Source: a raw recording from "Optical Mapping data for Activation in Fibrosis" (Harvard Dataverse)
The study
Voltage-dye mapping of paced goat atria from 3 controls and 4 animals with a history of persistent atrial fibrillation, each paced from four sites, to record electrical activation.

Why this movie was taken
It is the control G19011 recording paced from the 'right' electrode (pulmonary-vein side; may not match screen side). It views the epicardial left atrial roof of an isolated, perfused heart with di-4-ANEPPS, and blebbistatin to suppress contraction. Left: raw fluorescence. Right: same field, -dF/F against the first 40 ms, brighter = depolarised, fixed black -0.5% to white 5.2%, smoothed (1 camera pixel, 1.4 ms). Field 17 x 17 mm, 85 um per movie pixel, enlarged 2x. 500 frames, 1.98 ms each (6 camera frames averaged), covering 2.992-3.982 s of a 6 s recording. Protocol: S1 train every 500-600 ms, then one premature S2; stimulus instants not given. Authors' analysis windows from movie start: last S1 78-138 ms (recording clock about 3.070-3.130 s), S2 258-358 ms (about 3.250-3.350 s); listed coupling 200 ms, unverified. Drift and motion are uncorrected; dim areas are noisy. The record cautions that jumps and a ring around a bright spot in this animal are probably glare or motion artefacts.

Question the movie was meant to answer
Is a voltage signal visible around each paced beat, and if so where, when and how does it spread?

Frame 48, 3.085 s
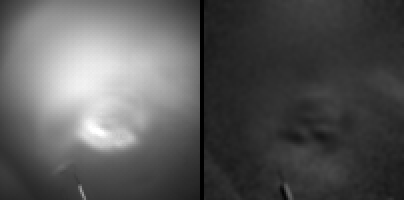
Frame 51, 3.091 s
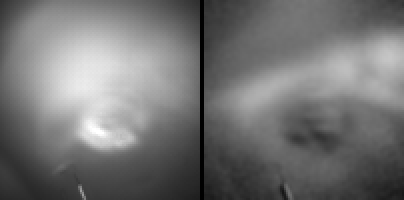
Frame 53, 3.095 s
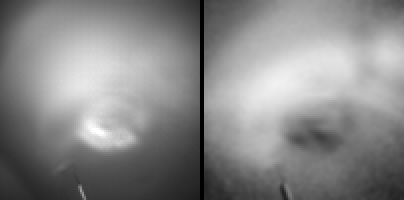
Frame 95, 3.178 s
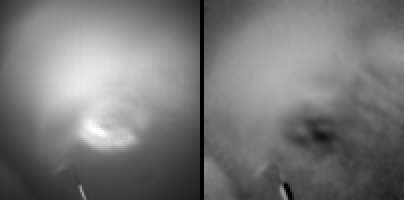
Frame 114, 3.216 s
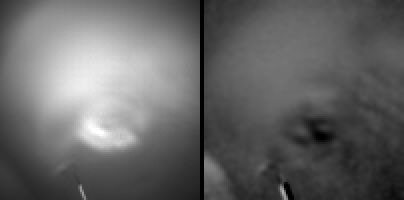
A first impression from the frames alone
A band about 12-14 mm long lights almost at once in both beats, too fast for conduction along it. Seen: a curved band brightens over nearly its full length by 3.091 s and again at the same place by 3.288 s, filling within about 2-4 ms, and its crest stays in place while both flanks fill. Known: the fastest Bachmann's bundle value cited in the notes is 1.7 m/s. Inference: the surface is probably not carrying the wave along the band. A subsurface bundle feeding a line of near-synchronous breakthrough, or a front arriving side-on, would fit. The fixed crest favours a line source. Repetition by a premature beat argues for anatomy over chance.

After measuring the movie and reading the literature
Heart strip lights almost at once, from two ends
In one healthy goat heart a 15 mm strip of the left atrial roof appears to fire within about 2 to 3.5 ms in two successive beats, but it starts at two places and fills the middle last, and light spreading in the tissue can make fast but ordinary conduction look this quick.

The band is real, but the claim that it is too fast for conduction does not hold. It leads the atrial roof in 2 of 2 beats of this one control animal, at the same place. Over 15.5 mm, local activation spans 2.0 ms in the regular beat and 3.4 ms in the premature one. No other movie of the five opened shows such near-synchrony; G19003 has a band of similar form that conducts one way at roughly 0.8 m/s. The decisive tests, pacing from other sites and recording the inner surface, could not be run.

The band does not light as a uniform line. Its right end is first, a second early place lies at the left, and the middle is last in both beats. This order holds in 12 of 12 analysis settings for the regular beat and 10 of 12 for the premature one. The right-to-left lag grows from about 1.1 to 2.6 ms with prematurity. That suggests conduction between entries (inference).

Could imaging have produced the speed? In part, yes. Blur and averaging leave a single plane wave at its true speed, and such a wave would need 7-14 ms, so one front along the band is unlikely. When two waves meet, however, the same blur shortens the span strongly. For the premature beat, two entries with conduction at 1.7 m/s and 1.5 mm blur match the span, the depth and place of the late middle, and the lag. The regular beat fits less well: it needs 2 mm blur or about 2.5 m/s, and the modelled meeting point is 6-9 pixels off. Modelled flank lags are also too short in most places. The real light spread was not measured, and entry points were taken from the data.

A broad wave from depth therefore stays possible, helped by weak early signals at the top and bottom of the field. A line of breakthrough also stays possible. Upstroke shape differs between band and most flanks, but the dim right side runs against this, and a simulation at this frame rate could not tell the depth directions apart. I give that test no weight. Lower-flank timing also counts against a clean line: it is later at only 3 of 5 positions in the regular beat.

Lange 2021 does not describe the band in its text. Human Bachmann's bundle studies already report areas activated faster than 1.7 m/s and entry from several sites. What is left is one goat example of a known kind, with its cause untested.

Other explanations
1. Broad or oblique arrival of a wave already under way deeper or outside the field, about 22%. For: a slow early signal at frame 48 reaches 24% of amplitude at the top and 40% at the bottom against 9-12% on the band; 55% of the field crosses within one 2 ms window in both beats; S1 is poorly fitted by surface conduction. Against: the early signal may be scattered light.
2. Line of breakthrough from a buried bundle (first reader's favoured form), about 18%. For: the upper flank lags everywhere and the site recurs. Against: two ends and a late middle; the right-left lag more than doubles in S2. Upstroke shape does not decide: steepest-rise fraction is lower on the band (0.43-0.54) than on the upper and left lower flanks (0.59-0.72), which published work would read as spread along fibres or parallel to the surface, but lowR reads 0.51 and 0.34, the order is lost at top, bottom or lowR after foot removal, and in my simulation at this frame rate breakthrough, surface-first and flat cases all gave 0.48-0.51. The test has no shown power here.
3. Mainly glare, curvature or background light, about 7%. For: the record warns of it; dim lower area is unreliable. Against: the ridge appears in steepest-rise timing too and lies above the glare ring, unsaturated.
4. A single front, running along the band or arriving side-on from one flank, about 3%. Against: a single plane wave at 1.0 or 1.7 m/s keeps its speed under blur and would span 7-14 ms; the upper flank lags, and two early ends exist.

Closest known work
Nearest: PMC8658171 (opened), human Bachmann's bundle in sinus rhythm: areas of simultaneous activation above 1.7 m/s, with waves entering from both sides; broad waves from beneath and remote activity are discussed. Differs: human patients, electrodes, and those areas did not conduct to surrounding tissue. Left as new: only a paced goat example by dye imaging in one animal, repeated in a premature beat.
PMC7355925 (opened): right, middle and left entries into Bachmann's bundle. Same multi-entry pattern; differs in species, rhythm, method.
PMC6798176 (opened): upstroke fraction low along, high across fibres in mouse ventricle.
PMC4164003 (opened): simulated optical upstrokes, prolonged foot for waves moving toward the surface.
PMC4400155 (opened): depth and lateral scatter components of the optical upstroke, rabbit ventricle.
PMC7047215 (abstract only): simulated epicardial breakthroughs in AF.
PMC8496790 (opened): source paper, does not report it.

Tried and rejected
My first reading, that averaging and blur could not create the speed, was wrong. It rested on a single plane wave, which blur leaves unchanged; two meeting waves are shortened strongly. The upstroke-shape argument against breakthrough was dropped because the simulation did not separate the cases, and simulated values do not explain the measured contrast either. Thresholds and smoothing do not change the two-ended order except at 80% in S2. Fast apparent conduction is not unique: control G19009 has a median of 1.5-1.6 m/s, against 1.9 and 1.4 m/s in G19011. Simulations used one transverse speed (0.8 m/s) and Gaussian blur only. G19004's S2 map was too incomplete. G19012 was not opened.

